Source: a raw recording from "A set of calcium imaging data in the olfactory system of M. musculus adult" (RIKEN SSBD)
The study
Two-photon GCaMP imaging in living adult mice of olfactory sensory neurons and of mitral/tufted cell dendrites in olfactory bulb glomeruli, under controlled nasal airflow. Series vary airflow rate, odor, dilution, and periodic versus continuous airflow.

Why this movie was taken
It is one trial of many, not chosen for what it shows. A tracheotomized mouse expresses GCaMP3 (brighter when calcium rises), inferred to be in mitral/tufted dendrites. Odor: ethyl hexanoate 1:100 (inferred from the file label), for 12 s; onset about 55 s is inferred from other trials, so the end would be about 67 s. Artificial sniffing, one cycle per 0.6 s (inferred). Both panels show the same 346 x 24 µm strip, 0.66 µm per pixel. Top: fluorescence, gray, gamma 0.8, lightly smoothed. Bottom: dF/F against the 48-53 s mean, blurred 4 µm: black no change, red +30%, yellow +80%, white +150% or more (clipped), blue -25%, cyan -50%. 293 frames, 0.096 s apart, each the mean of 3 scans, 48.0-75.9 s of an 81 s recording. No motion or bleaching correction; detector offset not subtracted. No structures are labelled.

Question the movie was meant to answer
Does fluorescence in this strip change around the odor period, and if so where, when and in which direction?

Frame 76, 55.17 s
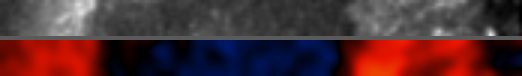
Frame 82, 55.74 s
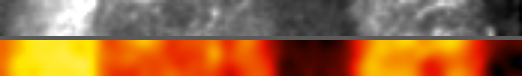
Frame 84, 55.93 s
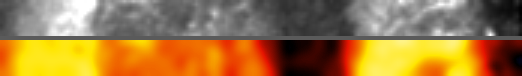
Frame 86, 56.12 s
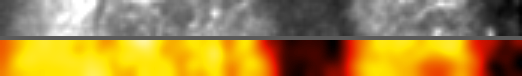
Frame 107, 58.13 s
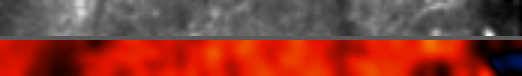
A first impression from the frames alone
One glomerulus flips from among the strongest excitation to deep suppression during constant odor. The frames show the territory near +85% at 55.74-56.12 s, near baseline at 58.32 s, below it at 59.08 s and clearly suppressed through 67.11 s, while beyond-gap tufts are still excited. The border is sharp and fluorescence recovers after odor, so bleaching is a poor explanation. Established: periglomerular and short-axon circuits can inhibit tufts, and receptor neurons adapt. Adaptation of odor drive alone would return tufts to baseline, so going below it needs either inhibition or loss of ongoing receptor input. The change of sign with time within one odor presentation means a single averaged odor response would hide it.

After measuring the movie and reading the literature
Strongly excited glomerulus goes silent during constant odor
In all three trials examined, one mouse olfactory-bulb glomerulus was strongly excited for a few seconds, then fell below its resting level and almost stopped pulsing with the sniffs while the odor continued; when its pulses came back they fell at a very different point of the sniff.

Limits first. The cause of the suppression could not be tested: no receptor-axon, drug, dilution or odor-free movie was available. All evidence is three trials of one glomerulus.

The observation holds in 3 of 3 trials. The brightest territory rises at 55.2 s to +0.91 dF/F, crosses zero near 58.8 s and averages -0.27 at 63-66.8 s, while the right-hand glomerulus stays at +0.33. Two further trials cross at 58.1 and 60.1 s; the third dip is shallow (-0.14) and does not clear the baseline ripple troughs. It occurs in one of four territories measured. Both panels agree, the right-hand structures move half a pixel or less and the signal recovers, so motion, bleaching and display are poor explanations. No clean motion estimate exists for the left territory itself. Averaging, cropping or offset cannot reverse the sign of one territory alone.

The tools add what still frames could not show. Before odor this territory has the strongest sniff-locked ripple in the strip. In the negative phase the ripple nearly vanishes, and fluorescence ends at similar levels (0.241, 0.232, 0.240) from different baselines (0.402, 0.383, 0.314). The lowest baseline gives the shallowest dip. The level still drifts down during odor. The simplest inference is loss of ongoing activity.

What removes it is open. The first reader rightly listed inhibition or lost receptor input. The strong first drive and slow recovery in two trials lean slightly to input loss. Published suppression often accompanies lower glutamate, but suppressive responses can also vanish when glutamate receptors are blocked. The right glomerulus also dips after odor, without a phase change, so dips have no single signature.

One unexpected feature: the returning ripple is shifted 138-139 degrees in 3 of 3 trials. All 21 late cycles, and none of 30 baseline cycles, run opposite to the mean baseline cycle; neighbours shift at most 24 degrees, and subtracting neighbour signal does not remove it. It is already present during the 56-59 s decline and drifts back slowly, so it is not specific to recovery. It was found post hoc, and its cause is unknown.

The nearest paper opened, PMC8059884, reports biphasic responses in 3.5% of glomerulus-odor pairs and the input-loss idea; PMC8474650 reports polarity change across presentations. The flip is therefore a new case of a known kind. The phase-shifted return was not found in print, but searches were limited to open papers and the probable source paper, on sniff-phase coding, could not be read. Imaging receptor axons of this glomerulus with a dilution series would decide.

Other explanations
1. Circuit inhibition overriding intact input. For: established circuitry; R active throughout; published blocker data. Against: slow recovery after neighbours stop, near-loss of ripple, no suppression in adjacent M1. None of these excludes it. 0.4, or mixed with input loss.

2. Receptor-level inhibition by the odorant alone. Against: the same odor first excites this glomerulus most. Below 0.1.

3. Motion or focus. Against: R moves 0.5 px or less, reversal within one odor presentation, three repeats. Texture correlation in L falls from 0.99 to 0.76-0.83 in suppression, but also falls in R in trial 20 (0.84); that drop is partly expected when signal dims. About 0.03.

4. Bleaching. Against: recovery to -0.05, +0.01, +0.19 at 74-76 s. About 0.01.

5. Display, baseline or offset artefact. Against: both panels agree and the sign survives any constant offset. Percentages do depend on it. About 0.01.

6. Airflow or sniff clock changing. Against: M1, M2 and R keep phase within 24 degrees.

7. For the phase shift only: contamination by neighbouring light. Against: subtracting M1 or M2 leaves 142-168 degrees.

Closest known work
Nearest paper opened: PMC8059884 (passages). Glutamate imaging on mitral/tufted dendrites: excited-then-or-also suppressed responses in 3.5% (26/748) of glomerulus-odor pairs; high concentration produces adapting responses; mitral/tufted suppression usually comes with lower glutamate, attributed to receptor-neuron adaptation, receptor inhibition or external tufted inhibition. Same: biphasic sign and the input-loss idea. Left as new: the ripple loss with a similar final level across trials, and the phase-shifted return, neither seen in the passages read.

Other opened papers (passages only):
- PMC8474650: polarity change across repeated presentations (18/500 glomerular measurements), not within one.
- PMC8578712: suppressive responses persist with a GABA-B blocker, vanish with APV+NBQX.
- PMC4585128: habituation through peripheral adaptation; no dip below baseline seen.
- PMC13116878: glomerulus-specific resting activity, partly airflow-driven.
- PMC7335155, PMC4672005, PMC3610170, PMC8369031: related, no match seen.

Not opened: PMC6666444 (Lecoq 2009, "Peripheral adaptation codes for high odor concentration in glomeruli"), unavailable, probably close. PMC7378796, on respiration-locking of receptor and projection neurons, was returned and not opened.

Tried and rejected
- Left-region registration gave 2-3 px and, in trial 17, up to 23-30 px. Not taken as motion, since the brightness gradient itself changes; so no valid local motion estimate exists for L during suppression.
- Frame z-scores (-2.0 to -3.3) rejected as the noise test because ripple dominates the SD; trough comparison used, which trial 20 does not pass.
- Recovery by a -0.1 threshold is not comparable for trial 20.
- The phase shift was found while looking, not predicted. The cycles are not independent; the unit is three trials of one glomerulus. It is not fixed: it drifts from about 150-160 degrees at 71 s to 111-120 at 75 s, so late frequency fits low (1.62-1.64 Hz).
- Phase values at small ripple amplitude (below about 0.025) and those straddling onset were not used.
- In the 56.4-58.8 s decline the phase is already -134 to -150 degrees, in 3 of 3 trials, so the shift begins before suppression and is not specific to recovery.
- Raw data processing: averaging three scans (0.096 s, 6.3 frames per sniff) slightly blurs ripple but cannot alias 1.67 Hz or shift one territory against another. The strip is a 24 um excerpt and L reaches the left edge, so the glomerulus is only partly seen. Records end at 75.9 s, before full phase recovery. Gray clips in up to 12% of L1 pixels at peak, not in the dip.

